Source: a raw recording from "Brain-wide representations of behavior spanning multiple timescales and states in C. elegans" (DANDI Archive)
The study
The authors record calcium across the head neurons of freely crawling adult C. elegans while measuring locomotion and feeding with a separate camera, and ask how neurons represent behaviour, over which timescales, and how this depends on the animal's state. Each recording lasts about 16 min; some animals receive one heat pulse halfway.

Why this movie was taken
It is one recording of the collection, not chosen for what it shows. A young adult (NeuroPAL strain SWF702) carries a nuclear green calcium indicator (GCaMP, brighter when calcium rises) and calcium-insensitive red nuclear proteins. Left: GCaMP as recorded, turning with the head. Top right: GCaMP centred and rotated to hold the head roughly still. Bottom right: red markers, aligned alike; changes shared with this panel are motion or focus. The excerpt is volumes 775-874 of 1615: 100 frames, 0.6 s apart, 0 to 59.55 s. An infrared laser warms the worm by about 10 C for 1 s at about 16 s (gone within 3 s). Maximum projection over depth, lightly smoothed, fixed contrast; pixel 0.36 µm. Alignment is rigid, so bending remains; fast movement smears nuclei; bleaching is uncorrected. Neurons are not identified; the picture may be rotated or mirrored. Behaviour is not displayed.

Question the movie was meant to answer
Does GCaMP signal in head nuclei change over the minute, in which spots and when, relative to the heat pulse and the head's movement, beyond changes shared with the red channel?

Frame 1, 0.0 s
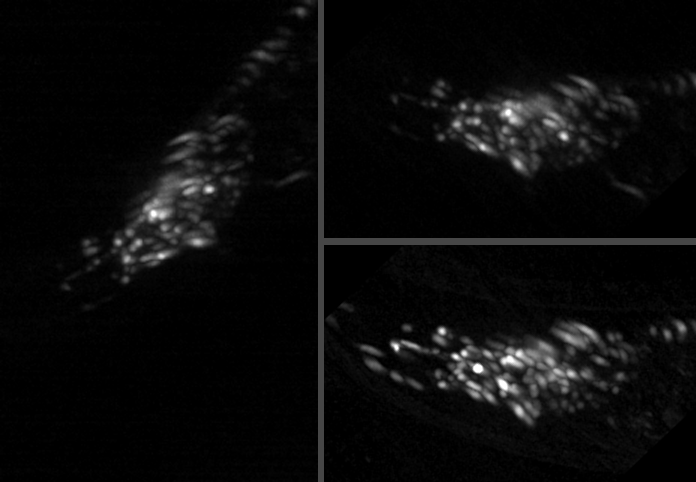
The head nervous system of a crawling worm is at its pre-stimulus baseline, with activity probably spread unevenly across its neurons. Nuclei crowd into the ganglia around the nerve ring, the main neuropil where sensory neurons, interneurons and motor neurons synapse. Sparser nuclei lie toward the nose, and a file trailing toward the body is probably the start of the ventral cord, whose motor neurons drive body bends.

From other work, sensory neurons feed interneurons that select forward crawling, reversal or turning, while head motor neurons drive steering and the pharyngeal network drives feeding. Depolarisation opens voltage-gated calcium channels, and nuclear GCaMP follows the calcium rise with some smoothing and delay. The heat pulse at about 16 s should engage thermosensory and noxious-heat pathways, which commonly trigger escape, and test whether the network's state then shifts briefly or persistently.

For now, a few nuclei in the mid and posterior ganglia are brightest in GCaMP, whereas different nuclei dominate the red channel, and several near the nose are clear in red but dim in GCaMP. This mismatch may reflect calcium or unequal expression; one frame cannot separate them. The head lies oblique to the body's file of nuclei, but its direction of travel is unknown.

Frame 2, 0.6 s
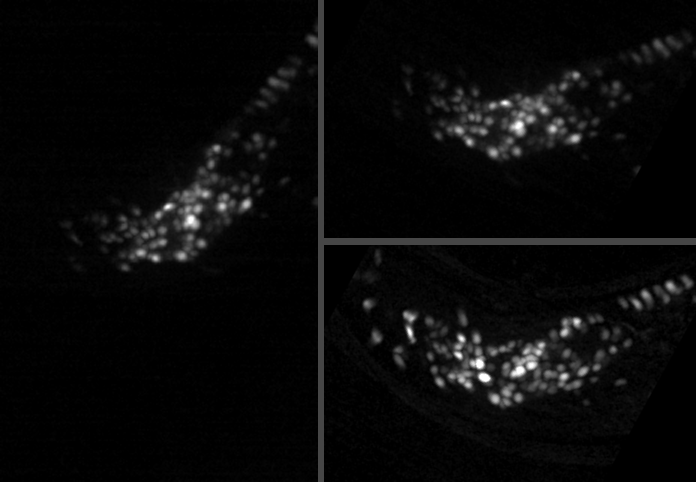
The worm is bending its head: within 0.6 s the anterior ganglia and the file of nuclei behind them go from a nearly straight line to an arc. Both channels show the arc, so it is posture, not calcium. *C. elegans* crawls on its side, so this is a dorsoventral bend, with head and neck muscles probably contracting on the concave side while the opposite side relaxes. If the file is the ventral cord, it joins the head on that concave side, making this a ventral bend. Whether it belongs to steering, a forward undulation or a reversal is unclear.

Many nuclei that looked like streaks are now round, so those streaks reflected rapid head movement. A mid-ganglion cluster is brightest in GCaMP, but I cannot match it securely to the earlier bright nuclei, so no calcium change is established. Nuclei near the nose remain dim in GCaMP yet clear in red, which suggests low baseline calcium or weak indicator expression there.

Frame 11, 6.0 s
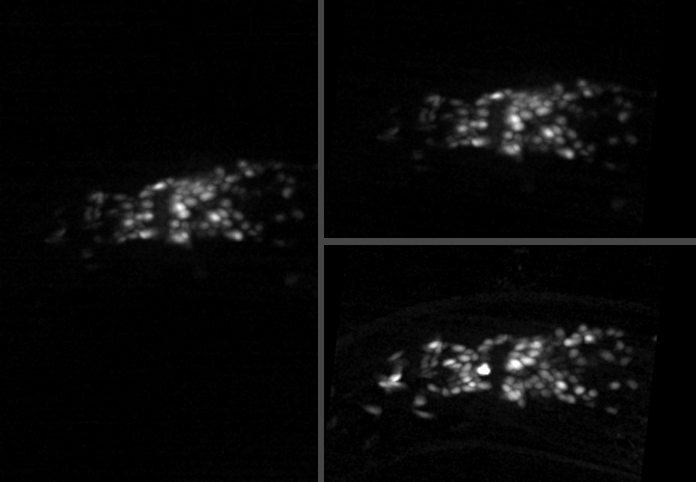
The worm swings its head repeatedly from side to side while hardly travelling: the arc seen earlier opens by 1.2 s, returns by 2.4 s, relaxes by 3.6 s, forms again by 4.8 s, and has reversed to a slight opposite curve by 6.0 s. Both channels share this, so it is posture. Alternation every second or so suggests head motor neurons driving dorsal and ventral muscles in turn. The animal's behaviour record gives a mean of only 0.01–0.02 mm/s forward, with about three pharyngeal pumps per second, so these are probably head swings of a feeding, nearly stationary worm rather than travelling undulation.

As the head straightens, a nucleus-poor band separates the anterior ganglia from those behind in both channels, probably the nerve ring, where axons and synapses exclude cell bodies. A GCaMP cluster just behind it can now be followed and stays brightest through opposite postures, pointing to tonic calcium or strong expression, not bend-locked activity. A nucleus at the ganglion's edge, on the ventral-cord side, varies more, but overlap could explain this. The nose nuclei stay dim in GCaMP.

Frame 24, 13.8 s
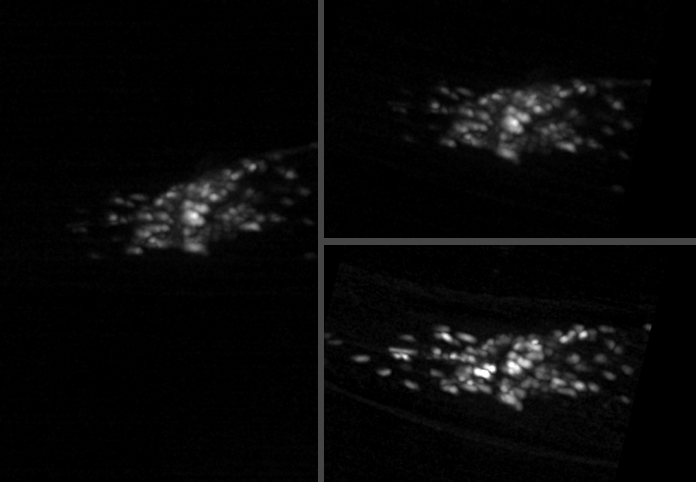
Still before the heat pulse, the worm bends its head and neck back and forth, then begins to crawl backward. The head pivots steeply against the body by 8.4 s, relaxes by 9.6 s, pivots again by 11.4 s and swings back by 13.8 s. During the steep pivots the file of nuclei lies on the convex side, opposite to the bend at 0.6 s, so if it is the ventral cord, the neck is now bending dorsally. At 8.4 s the nose curves the other way, so anterior and neck muscles are probably driven out of phase. At 13.8 s nuclei in both channels smear along the body axis; the behaviour record shows a spontaneous reversal from 12.0 s, so this lengthwise movement is backward.

The GCaMP cluster behind the presumed nerve ring stays among the brightest nuclei, but it dims by about a fifth around 11–13 s while its red signal hardly changes. Its calcium may therefore not be strictly tonic, although smearing could contribute. Nuclei along the ganglion edge opposite the file stand out at 8.4 and 12.6 s, when the nose bends toward the file. Bend-tuned head motor neurons could do this, but so could crowding of nuclei as the tissue bends.

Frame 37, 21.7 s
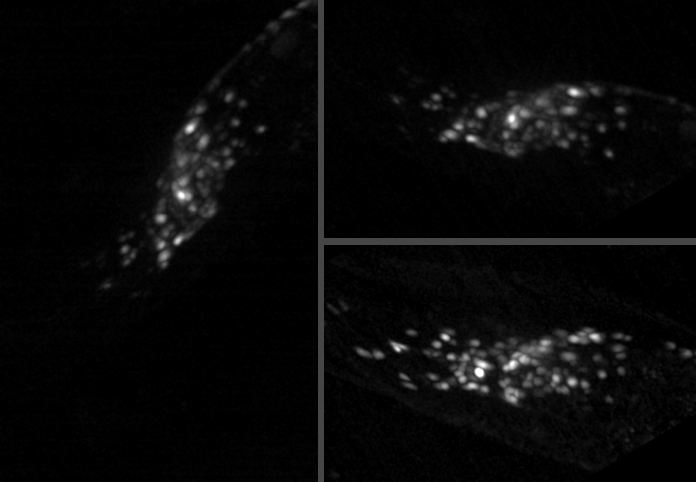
The heat pulse makes the worm flinch and start backing, dims GCaMP across the whole head for a moment, and is followed within about 2 s by a calcium rise in a small set of neurons. Streaks begin at the dorsal edge at 16.2 s and cover the head at 16.8 s, when the behaviour record marks the start of a reversal. Reversal is the first step of the reverse-turn-forward escape that a head-targeted heat pulse evokes (PMC7100941). The worm had also reversed briefly just before, so this animal alone cannot prove the cause. Feeding changes too: pumping, about three per second at first, is absent from 18 s.

At 16.8 s the head's GCaMP falls to roughly two thirds relative to red, and takes 3–4 s to recover. Two other heated worms dip in the same volume, and two unheated worms do not, even when smeared. A loss this fast and shared is probably the indicator dimming as it warms, rather than calcium falling in every neuron at once, though the two cannot be separated here.

From 18.6 s a GCaMP nucleus in the posterior ganglia, beside the start of the file, rises to at least twice its earlier level by 21.7 s, with little red change. No nucleus there had brightened like this during the earlier reversal. One on the opposite edge ahead of the nerve ring stands out at 20.5 and 21.7 s. The delay suggests recruited interneurons or motor neurons, or slow nuclear GCaMP.

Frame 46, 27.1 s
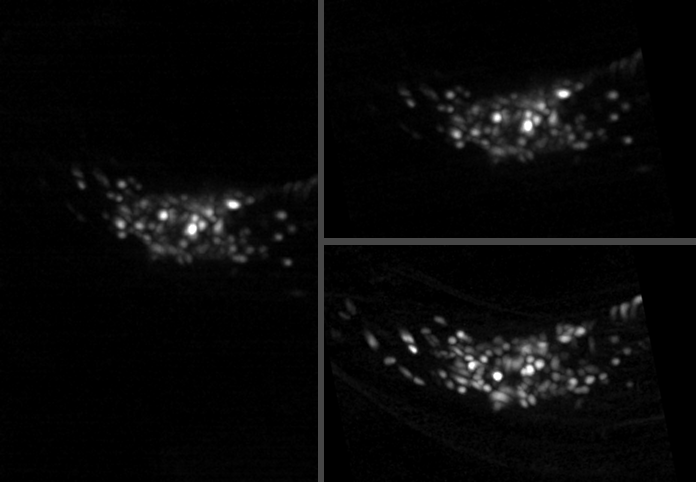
The worm keeps crawling backward, and at least one candidate neuron holds its calcium high long after the warmth has gone. The behaviour record gives continuous backing at about 0.05–0.06 mm/s until 27.1 s, and pumping stays absent. During this backing the head sweeps through a wide angle: at 21.7 s the file lies on the neck's convex side, the head swings across through 25.3 s, and by 27.1 s the file side is concave in both channels.

The posterior GCaMP nucleus beside the file climbs to the display ceiling by 22.3 s and stays there through opposite bends, without a matching red rise. Its activity is therefore unlikely to be bend-locked; it fits a sustained reversal or arousal state, triggered by heat or arising spontaneously. A deeper posterior neighbour is prominent from 22.3 to 24.1 s, but its red signal rises as well, so crowding or focus may explain it.

Ahead of the nerve ring, one nucleus on the edge opposite the file fades by about 24 s, while another farther forward on that edge stays bright to the end of the reversal. One nearer the file rises from about 24 s and is prominent by 26.5 s. These changes could reflect head-bend circuits or the later phase of the reversal. Because the nose now bends toward the file without the first edge nucleus brightening, simple nose-bend tuning looks weaker.

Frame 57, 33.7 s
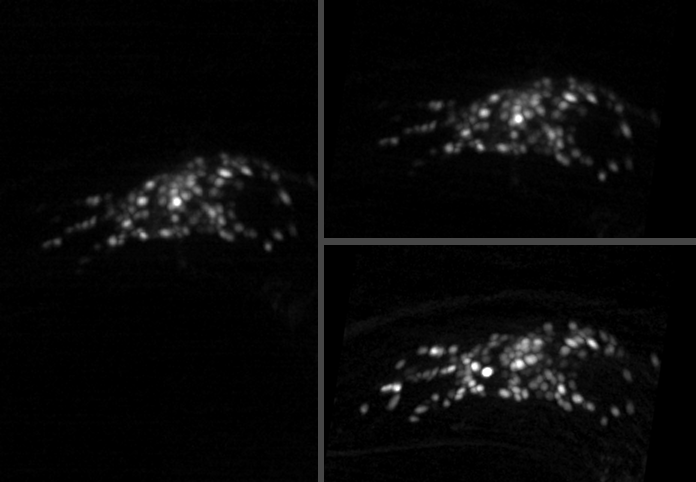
The worm ends its reversal and turns: it curls into a deep ventral bend, then unwinds into a dorsal one as it crawls forward, completing the reverse-turn-forward order of an escape. The behaviour record ends the reversal at 27.1 s, with forward speed of 0.03–0.05 mm/s afterwards. The nuclear file lies along the concave side, most strongly bent at 28–29.5 s, while the head swings by more than 80° to 30.1 s; the file then straightens by 31.3 s and is convex by 33.7 s. Its single row of beaded nuclei strengthens its reading as ventral cord. Lengthwise smearing at 32.5 s fits forward travel, and the head reorients sharply again by 33.7 s.

The posterior GCaMP nucleus beside the cord stays at the display ceiling to 28.3 s, then declines gradually, by about a quarter at 33.7 s, while nearby red nuclei remain steady. Its calcium probably falls slowly once backing stops, which fits an ending reversal or arousal state better than bend tuning. The cord-side candidate ahead of the ring stays prominent through the turn to 32.5 s and weakens at 33.7 s, with the dorsal bend, consistent with turn- or bend-linked activity. The central cluster is also at the display ceiling, so any change in its calcium would be hidden.

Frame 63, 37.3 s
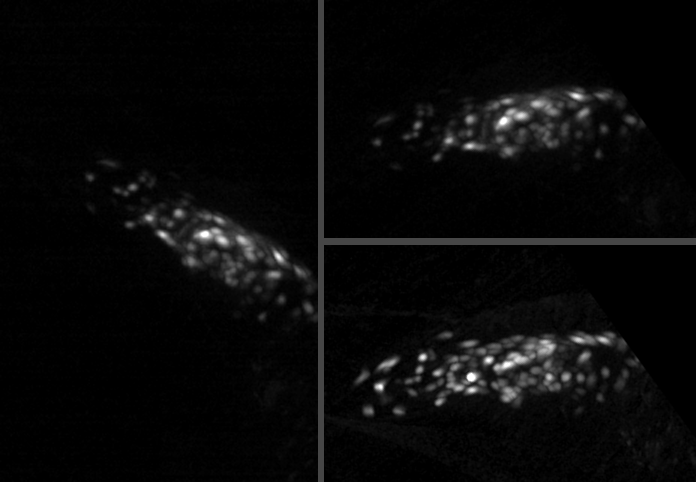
The worm holds a dorsal neck bend during slow forward travel, then starts a new reversal and reorients its head quickly. From 34.3 to 35.5 s the head stays steeply angled with nuclei mostly round, so movement is slow. At 36.1 s, when the behaviour record marks the onset of backing, both channels smear lengthwise, and by 37.3 s the head has swung through more than 50°. The cord remains on the slightly convex side, so this is not simply a new ventral bend. Instead, the head takes on the direction the neck had just held, as expected of a worm backing along its own track.

Nuclei on the edge opposite the cord, beside the presumed nerve ring, brighten in GCaMP from 34.3 s, in part with a rise in red. At least one ring-edge nucleus has already dimmed by 36.7 s, once backing has begun, though others on the edge still stand out. This edge also stood out during earlier dorsal bends (8.4, 12.6 and about 21 s), which fits neck-bend-linked activity, but the fall at reversal onset also fits a link to forward crawling. The appearance at 37.3 s is confounded by smearing. The posterior neuron beside the cord shows no clear renewed rise.

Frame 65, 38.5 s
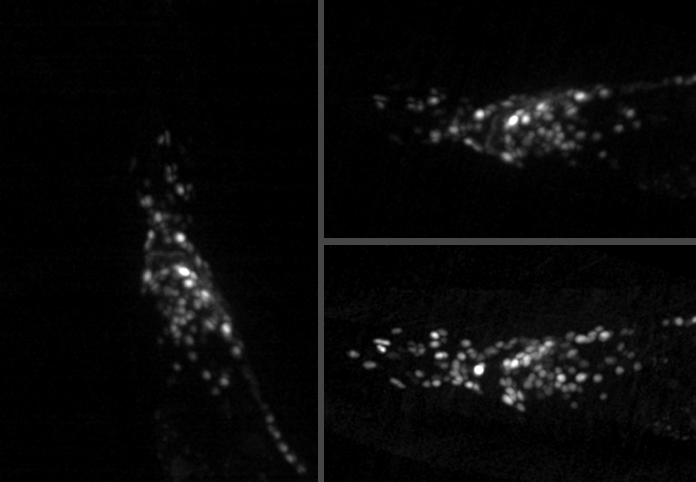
The worm unwinds its dorsal neck bend and begins a slight ventral one while backing. The head sweeps sideways through 37.9 s, and by 38.5 s the cord has moved from the convex to the mildly concave side, with nuclei round again as movement slows. This is the expected alternation of dorsal and ventral muscles, here within the reversal logged in the behaviour record.

With this switch, the GCaMP nucleus ahead of the nerve ring on the cord side becomes prominent, while those on the opposite edge stay modest even though less smearing should sharpen them. No matching red change is evident. A similar exchange accompanied the ventral swing near 27 s, also late in a reversal, so either opposing bend-linked head circuits or reversal phase could explain it. The posterior neuron beside the cord again stands out, perhaps partly because motion has eased.

GCaMP, but not red, faintly outlines an arc in the nucleus-poor band and a thread reaching the cord nuclei. Some indicator probably lies in neurites, supporting the nerve-ring and ventral-cord identifications.

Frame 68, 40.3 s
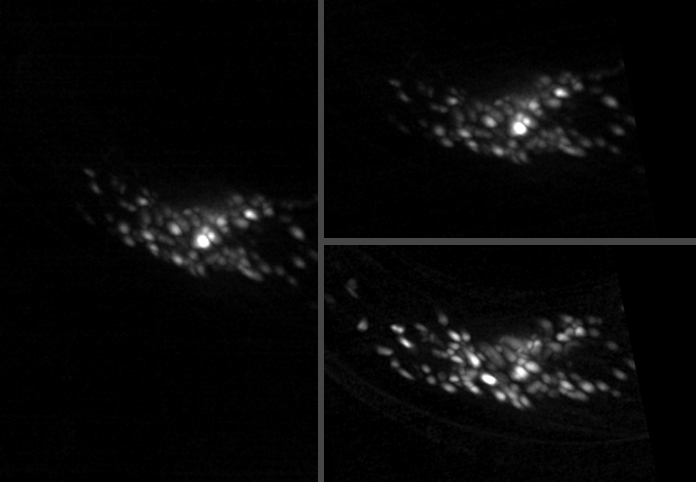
The worm, still backing, deepens its ventral bend, and the bend moves forward into its head. At 39.1 s the cord turns away mainly behind the ganglia. By 39.7 s the kink lies nearer the nerve ring, and by 40.3 s most of the head curves toward the cord side in both channels. Posture waves run forward along the body during backing, so this fits the reversal that the behaviour record ends at 40.3 s, although a separate ventral head contraction beginning a turn could contribute.

The posterior GCaMP neuron beside the cord stays prominent and brightens toward 40.3 s without matching red dominance, so its reappearance at 38.5 s was not just a single sharp frame. Renewed activity tied to reversal or turning is plausible. The cord-side nucleus ahead of the ring remains bright through 39.7 s, supporting ventral-bend or late-reversal linkage. At 40.3 s the ring gap closes as nuclei crowd and smear, so the central cluster's extra brightness may be overlap.

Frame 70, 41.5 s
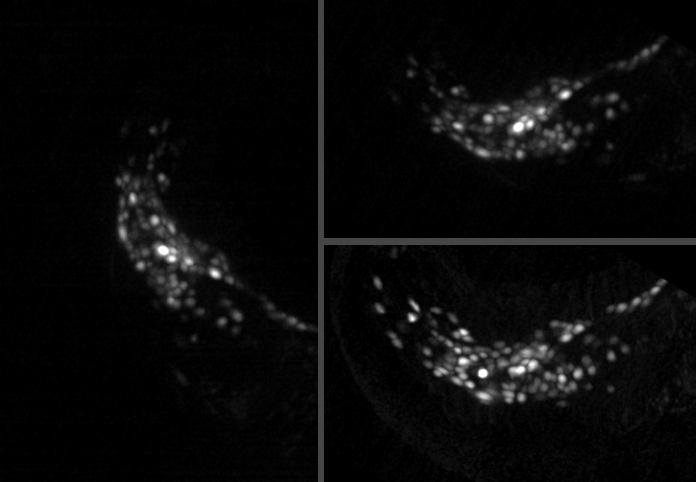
The worm ends its reversal and curls its head and neck into one deep ventral arc. At 40.3 s, when the behaviour record ends the backing, the nuclei are still stretched along the body. By 40.9 s the nose curves toward the cord side, and by 41.5 s nose, ganglia and cord form a continuous arc in both channels, with mostly round nuclei. Reversals often end in a ventral turn driven by ventral head motor neurons, and the order here fits that.

The posterior GCaMP neuron beside the cord stays bright, brightest at 40.9 s, so its activity spans the stop and the curl. The cord-side nucleus ahead of the ring grows no brighter as the bend deepens, so its calcium does not simply scale with curvature. Convex-edge nuclei stand out in both channels, probably from crowding.

The central cluster now separates into a bright nucleus and dimmer neighbours, supporting overlap at 40.3 s. A GCaMP thread bridges the gap between red nuclei leading to the cord, strengthening the neurite interpretation.

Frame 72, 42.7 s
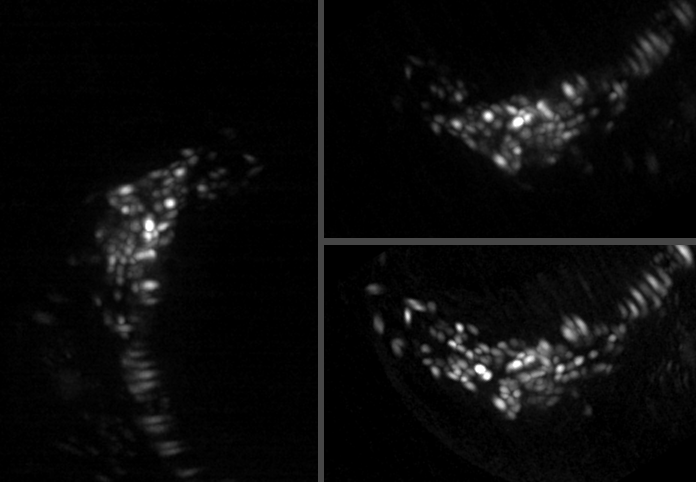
The worm swings its whole head and neck into a new heading while holding the deep ventral bend: this is the ventral turn that follows its reversal. Within 1.2 s the nose and cord rotate in the same sense by roughly 60°, the nose toward the concave ventral side, while the overall curvature changes little. At 42.1 s the head nuclei stretch lengthwise, but the cord nuclei smear across the body, so the neck is sweeping sideways. By 42.7 s the arc has sharpened into a kink just behind the nerve ring. Sustained ventral muscle contraction could produce this reorientation; with backing over at 40.3 s in the behaviour record, the sequence matches the deep turn after the heat-evoked reversal.

The cord-side GCaMP nucleus ahead of the ring stands out more by 42.7 s without a clear red counterpart, so its calcium probably rises with the turn. The posterior neuron beside the cord remains prominent but is already weaker than at 40.9 s; red nuclei there are smeared and bright too, so its calcium is hard to judge. Nuclei at the convex corner brighten in both channels, indicating crowding.

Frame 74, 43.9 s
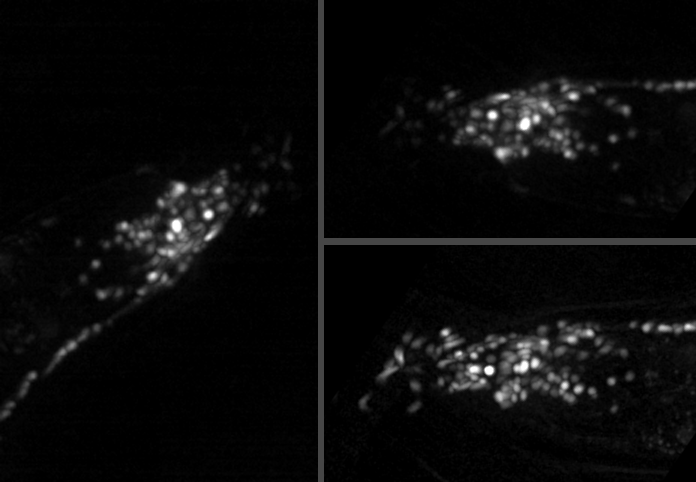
The worm unwinds its ventral bend and brings its neck into line with its head as it leaves the turn and crawls forward. The kink behind the nerve ring broadens by 43.3 s while the cord still sweeps sideways. By 43.9 s ganglia and cord form a nearly straight axis, roughly along the heading the head had already taken. A bend flattening as the neck follows the head is expected in forward crawling, and the behaviour record gives a forward mean of 0.07 mm/s from 42 s, the fastest forward run so far.

The bright GCaMP nucleus ahead of the ring, on the cord side, stays prominent after straightening, without a matching red nucleus. Its calcium is therefore not tied to momentary ventral curvature, though slow nuclear GCaMP decay could bridge this short interval. The posterior neuron beside the cord looks less dominant, but its red surroundings dim as well, so reduced overlap may explain it. The central nucleus stays brightest. A GCaMP thread again links head and cord across a gap in red nuclei, supporting the neurite reading.

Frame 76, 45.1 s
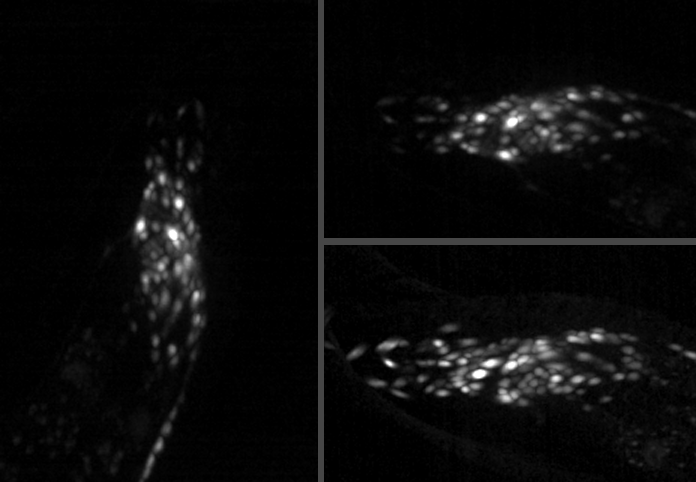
The worm swings its head into a new dorsal bend, and the neck then follows, as expected of the forward crawling its behaviour record shows. By 44.5 s the head has turned sharply and the cord lies on the convex side. By 45.1 s the head holds nearly the same heading while the cord rotates toward it. The head has led the neck twice now, and the lengthwise smearing at 45.1 s fits fast motion.

A GCaMP nucleus on the edge opposite the cord, beside the nerve ring, brightens in both frames without a matching red rise. It had begun to rise by 42.7 s, while the neck was still bent ventrally, so a link to forward crawling fits better than dorsal bending alone, though crowding clouds its first rise. A faint GCaMP thread runs backward from near it, perhaps a dorsal-cord neurite; RMED or RID could fit, and RID activity increases during forward movement (PMC5120884), but neither is identified. The cord-side nucleus ahead of the ring is still bright at 45.1 s, so the two are not strictly antagonistic. The posterior neuron beside the cord stays modest, consistent with waning reversal- and turn-related activity.

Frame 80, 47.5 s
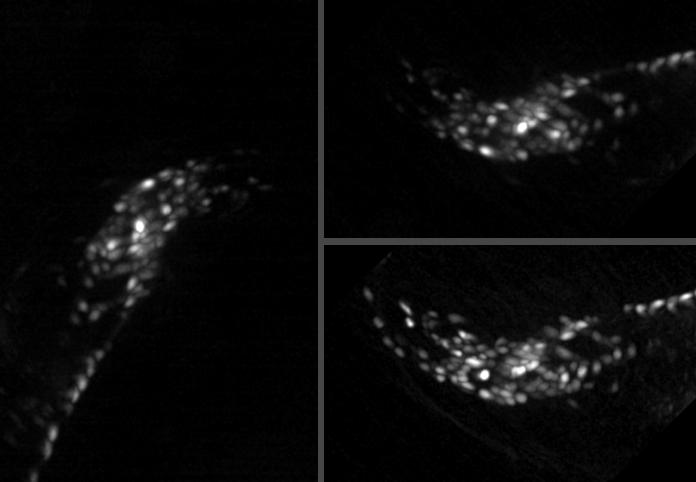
The worm passes a ventral bend from head to neck, strengthening the case for forward crawling. At 45.7 s the nose already tips toward the cord while the neck still curves dorsally; the axis straightens by 46.9 s, and by 47.5 s nose and neck both arc ventrally, with the cord on the concave side. Dorsal muscles probably relax as ventral ones contract, first in the head and then behind it.

The GCaMP nucleus ahead of the nerve ring on the cord side dims between 46.9 and 47.5 s, while a strong red nucleus close by persists, so its calcium probably falls. It falls just as the ventral bend forms, and the opposite-edge nucleus stays prominent, so my simple ventral- and dorsal-bend assignments for these two now look weaker. Travel direction, bend phase or slow nuclear decay may contribute. The posterior neuron beside the cord shows no clear rise during this bend, favouring a link to the earlier turn or possible reversal over ventral curvature. The central nucleus stays bright.

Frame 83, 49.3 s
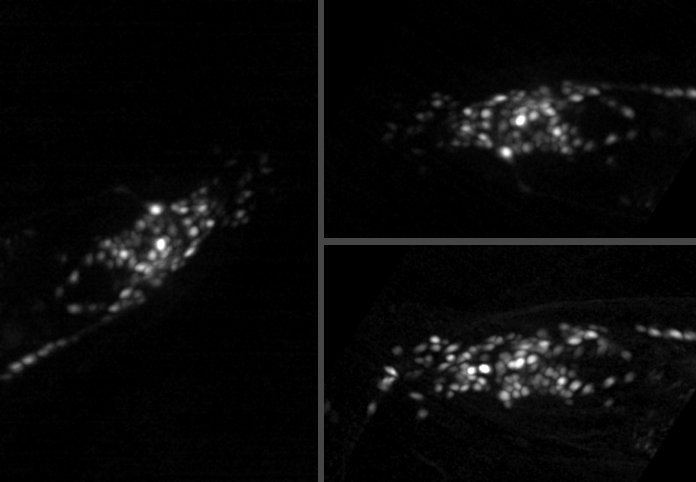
The worm releases its ventral bend from front to back and starts a dorsal one at the nose, as expected of continued forward crawling. Head and neck both curve ventrally at 48.1 s. By 48.7 s the head is straight while the neck is still bent, and by 49.3 s the neck has straightened too, with the nose tipping away from the cord in both channels. Ventral muscles probably relax in sequence as dorsal muscles contract ahead of them.

The GCaMP nucleus on the edge opposite the cord stays bright through the ventral bend and on to 49.3 s, without a matching red rise. Sustained forward-linked calcium fits better than pure bend tuning, although less overlap at this exposed edge may help it stand out. A GCaMP thread now visibly trails back from beside it along the dorsal side, strengthening the dorsal-cord neurite reading; RID or RMED remain guesses.

The cord-side nucleus ahead of the ring recovers part of its brightness at 48.1–48.7 s, then fades by 49.3 s, so its decline is uneven rather than a single drop with the ventral bend. The posterior neuron beside the cord keeps fading, consistent with a quieter state after the turn.

